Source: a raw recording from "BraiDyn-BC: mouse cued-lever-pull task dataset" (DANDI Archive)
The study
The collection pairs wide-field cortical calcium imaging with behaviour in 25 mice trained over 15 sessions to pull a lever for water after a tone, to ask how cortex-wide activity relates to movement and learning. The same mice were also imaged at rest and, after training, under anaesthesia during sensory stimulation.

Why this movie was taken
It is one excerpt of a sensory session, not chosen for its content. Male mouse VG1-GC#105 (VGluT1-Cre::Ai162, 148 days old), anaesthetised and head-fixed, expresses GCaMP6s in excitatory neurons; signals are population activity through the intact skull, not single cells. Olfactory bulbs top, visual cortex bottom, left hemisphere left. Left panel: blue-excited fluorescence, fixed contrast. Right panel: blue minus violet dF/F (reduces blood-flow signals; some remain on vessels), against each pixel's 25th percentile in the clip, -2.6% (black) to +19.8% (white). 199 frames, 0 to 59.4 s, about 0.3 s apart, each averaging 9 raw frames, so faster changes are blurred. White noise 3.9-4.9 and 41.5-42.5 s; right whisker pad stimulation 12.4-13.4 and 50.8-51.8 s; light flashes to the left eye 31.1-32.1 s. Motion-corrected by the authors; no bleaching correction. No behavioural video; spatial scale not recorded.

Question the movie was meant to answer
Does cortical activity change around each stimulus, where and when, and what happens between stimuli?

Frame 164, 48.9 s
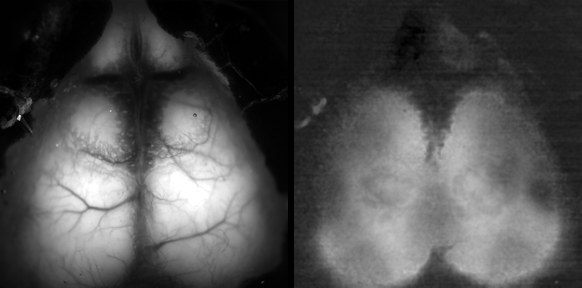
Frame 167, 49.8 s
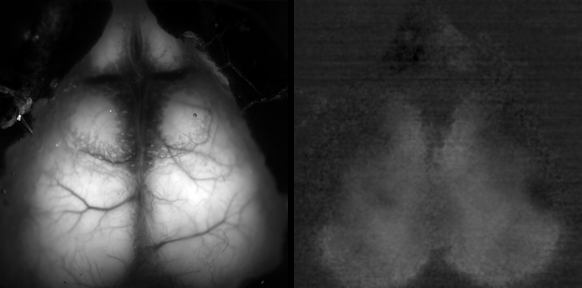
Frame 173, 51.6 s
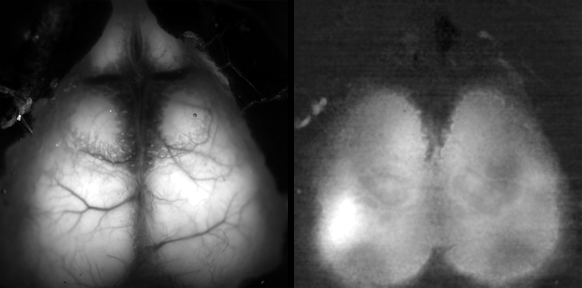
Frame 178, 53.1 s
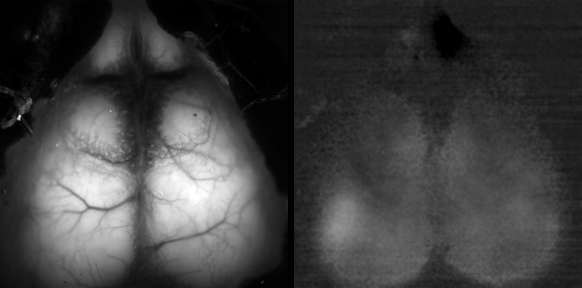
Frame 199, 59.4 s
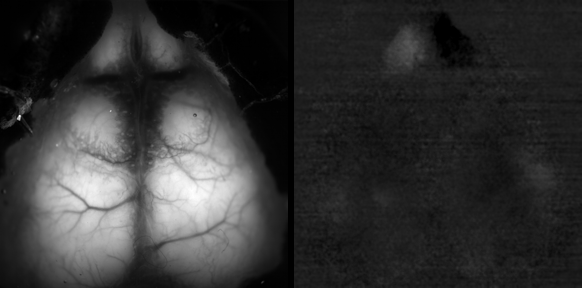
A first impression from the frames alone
A mirror-image anterolateral network switches on alone while medial cortex is low. Seen: at 54.3 s two oblique bands light up in both hemispheres, with a distinct medial edge and little activity elsewhere. Weaker versions appear at 8.7, 16.2-16.8, 40.5 and 43.5-44.1 s. They can follow a medial-posterior event or precede one (22.2 and 57.0 s). Known: orofacial sensory and motor areas lie anterolaterally and are linked by callosal fibres. Inference: this may be a separate resonant network, perhaps linked to mouth, licking, swallowing or breathing circuits, which no behavioural video can test here.

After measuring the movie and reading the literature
Front-side cortex sometimes activates alone under anaesthesia
In one anaesthetised mouse, matching patches at the front and sides of both brain halves sometimes lit up for about a second while the rest of the visible cortex stayed quiet; in two other mice the same region almost always lit up as part of a wider wave.

What cannot be tested comes first. There is no spiking, LFP, jaw or breathing record and no direct violet trace, so the cause of these events is open. Isolation is clear in only one of three anaesthetised mice.

Under fentanyl/midazolam/medetomidine this cortex shows waves every few seconds, strongest medially and posteriorly. At 54.3 s something different happens: two oblique bands over frontal and anterior somatosensory territory rise from 0.7% to about 6.3% in both hemispheres while medial frontal, retrosplenial and visual cortex keep falling. The change is in the raw blue signal, the inferred reference shows no transient, and the image moved no more than 0.05 pixel.

The same map returns at 3.9, 15.9 and 22.2 s (r 0.91-0.96). After allowing for indicator decay, 6 of 16 or 6 of 14 anterolateral-only onsets are isolated, depending on the decay constant. Three of the five passing at both settings are single-frame; 54.0 s is the one large, robust case, and the strong 15.6 s event passes at only one setting.

Two other anaesthetised mice show a similar domain, but isolated onsets are 0 of 3 or 1 of 5, and 0 of 13. There it leads or outlasts a wider wave. Correlation with medial cortex is 0.50-0.86. The awake clip also has 3 of 16 isolated anterior peaks, which weakens a purely anaesthetic account. I still favour a regional form of the slow oscillation, at about 0.7, as inference. A separate resonant network is not supported, and mirror symmetry is ordinary here (median 0.86).

The mouth-circuit idea was tested as far as possible: awake lick maps from the same mouse match weakly or not at all (-0.18 to 0.44).

The two largest anterolateral-dominant events each follow whisker stimulation by about 3.5 s. Across mice the counts are 2 of 2, 1 of 2 (plus one weak), and 0 of 2; p = 0.013 was computed after noticing the lag. It is a lead only.

Averaging nine raw frames hides spread faster than 0.3 s, so simultaneous onset is not shown. Baseline choice cannot make one region rise while another falls. One minute per mouse is too short for rates.

The source passages report stimulus maps, not this. The nearest paper opened, PMC5401891, classifies large slow-wave motifs and notes that lateral and frontal cortex lay outside its window. What remains is a largely non-spreading anterolateral example in one mouse; the papers most likely to have shown it already could not be opened.

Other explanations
1. Orofacial/licking/swallowing circuit (first reader): about 0.06. The one test available came out weak: awake lick-onset maps in the same mouse correlate 0.32 and 0.15 with the 54.3 s map, lick-regression maps 0.44 and -0.18; pull-onset maps -0.02 and 0.24. Not excluded, as licking and pulling overlap and no mouth or breathing signal exists here.
2. Late rebound after whisker stimulation, as a partial contributor: about 0.15. Main clip 2 of 2 stimuli are followed by the two largest AL-dominant events at about +3.5 s; other3 1 of 2 clearly (+3.3 s) and 1 weakly (+3.0 s); other2 0 of 2, one with an opposite-sign value. Circular-shift p = 0.013, but the lag was noticed after looking and two trials of one mouse drive it. The 22.2 s event comes 9.8 s after whisker onset; for 3.9 s, stimuli before the clip are unknown.
3. Phase lag of a wider travelling wave: the better account of most AL-dominant onsets in other2 and other3 and of 3.9, 22.2 and 57.0 s in main; about 0.15 for the isolated events. It does not fit 54.3 s, where the medial signal falls throughout and next rises at 57.0 s.
4. Blood flow, motion or display: about 0.02. Saturated pixels are 0.13% of the left panel and were left out of the blue traces. The event peaks near 6% on a scale ending at 19.8%.
5. Slow indicator decay hiding medial activity: 54.0-54.6 s stays AL-only at both tau values; 15.6 s does not.
6. Averaging or excerpting: each frame averages 9 raw frames, so spread faster than 0.3 s would look like simultaneous onset, and a brief weak medial event could be blurred. The baseline is each pixel's own 25th percentile in the clip, which changes offsets but not the rise against a falling medial signal. One 60 s excerpt per mouse makes isolation rates unreliable.

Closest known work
Nearest opened: PMC5401891 (passages). Voltage imaging in mice from deep barbiturate anaesthesia to waking; slow waves fall into a conserved repertoire of motifs (S to V, S to RS, V to M). Same: stereotyped recurring regional patterns. Differs: only events recruiting at least 50% of the imaged area were classified, and the authors say very lateral and frontal regions were outside the window and more motifs may exist. Left as new relative to it: a mostly anterolateral, non-spreading bilateral example in GCaMP6s under fentanyl/midazolam/medetomidine, in one mouse.
PMC10011502 (opened, passages): ketamine/xylazine, one hemisphere, three propagation modes; antero-posterior more frequent than postero-anterior. Same: anterior-first waves. Differs: propagating waves; no isolated event in the passages read.
PMC7189682 (opened, passages): ketamine, waves required to cover 75% of pixels.
PMC5328594 (opened, passages): spontaneous motifs in anaesthetised and awake mice, attributed largely to intracortical projections; figures not checked for this pattern.
PMC3928052, PMC6632233 and PMC6608481 (alternating motifs, mirrored local slow waves, somatomotor maps): not in the open collection. From title and memory they may already cover this.
PMC9722264 and PMC7835516: search results only.

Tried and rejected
Results against the reading: peak-and-threshold isolation found 6 of 20 AL peaks in main, but 0 of 15 in other2, 0 of 16 in other3, and 3 of 16 in the awake clip. Isolated medial peaks also occur: 2 of 16 in main, 3 of 15 awake. AL-only onsets are no commoner than medial-only ones in other3 (13 against 15-17) or other2 (3-5 against 3); in main they are (14-16 against 5-6). The 15.6 s event fails at tau = 1.5 s.
Rejected: blood flow by the inferred reference, motion, lick or pull maps as a match. White noise and light give no consistent positive AL profile; after light there is a late rise to 0.64 at about 5 s, not pursued.
Limits: AL masks come from NMF of the same data, and thresholds were chosen by hand.
Not done: raw violet, atlas registration, full sessions, rec_16131021, NMF of rec_16130662, frequency test for resonance.

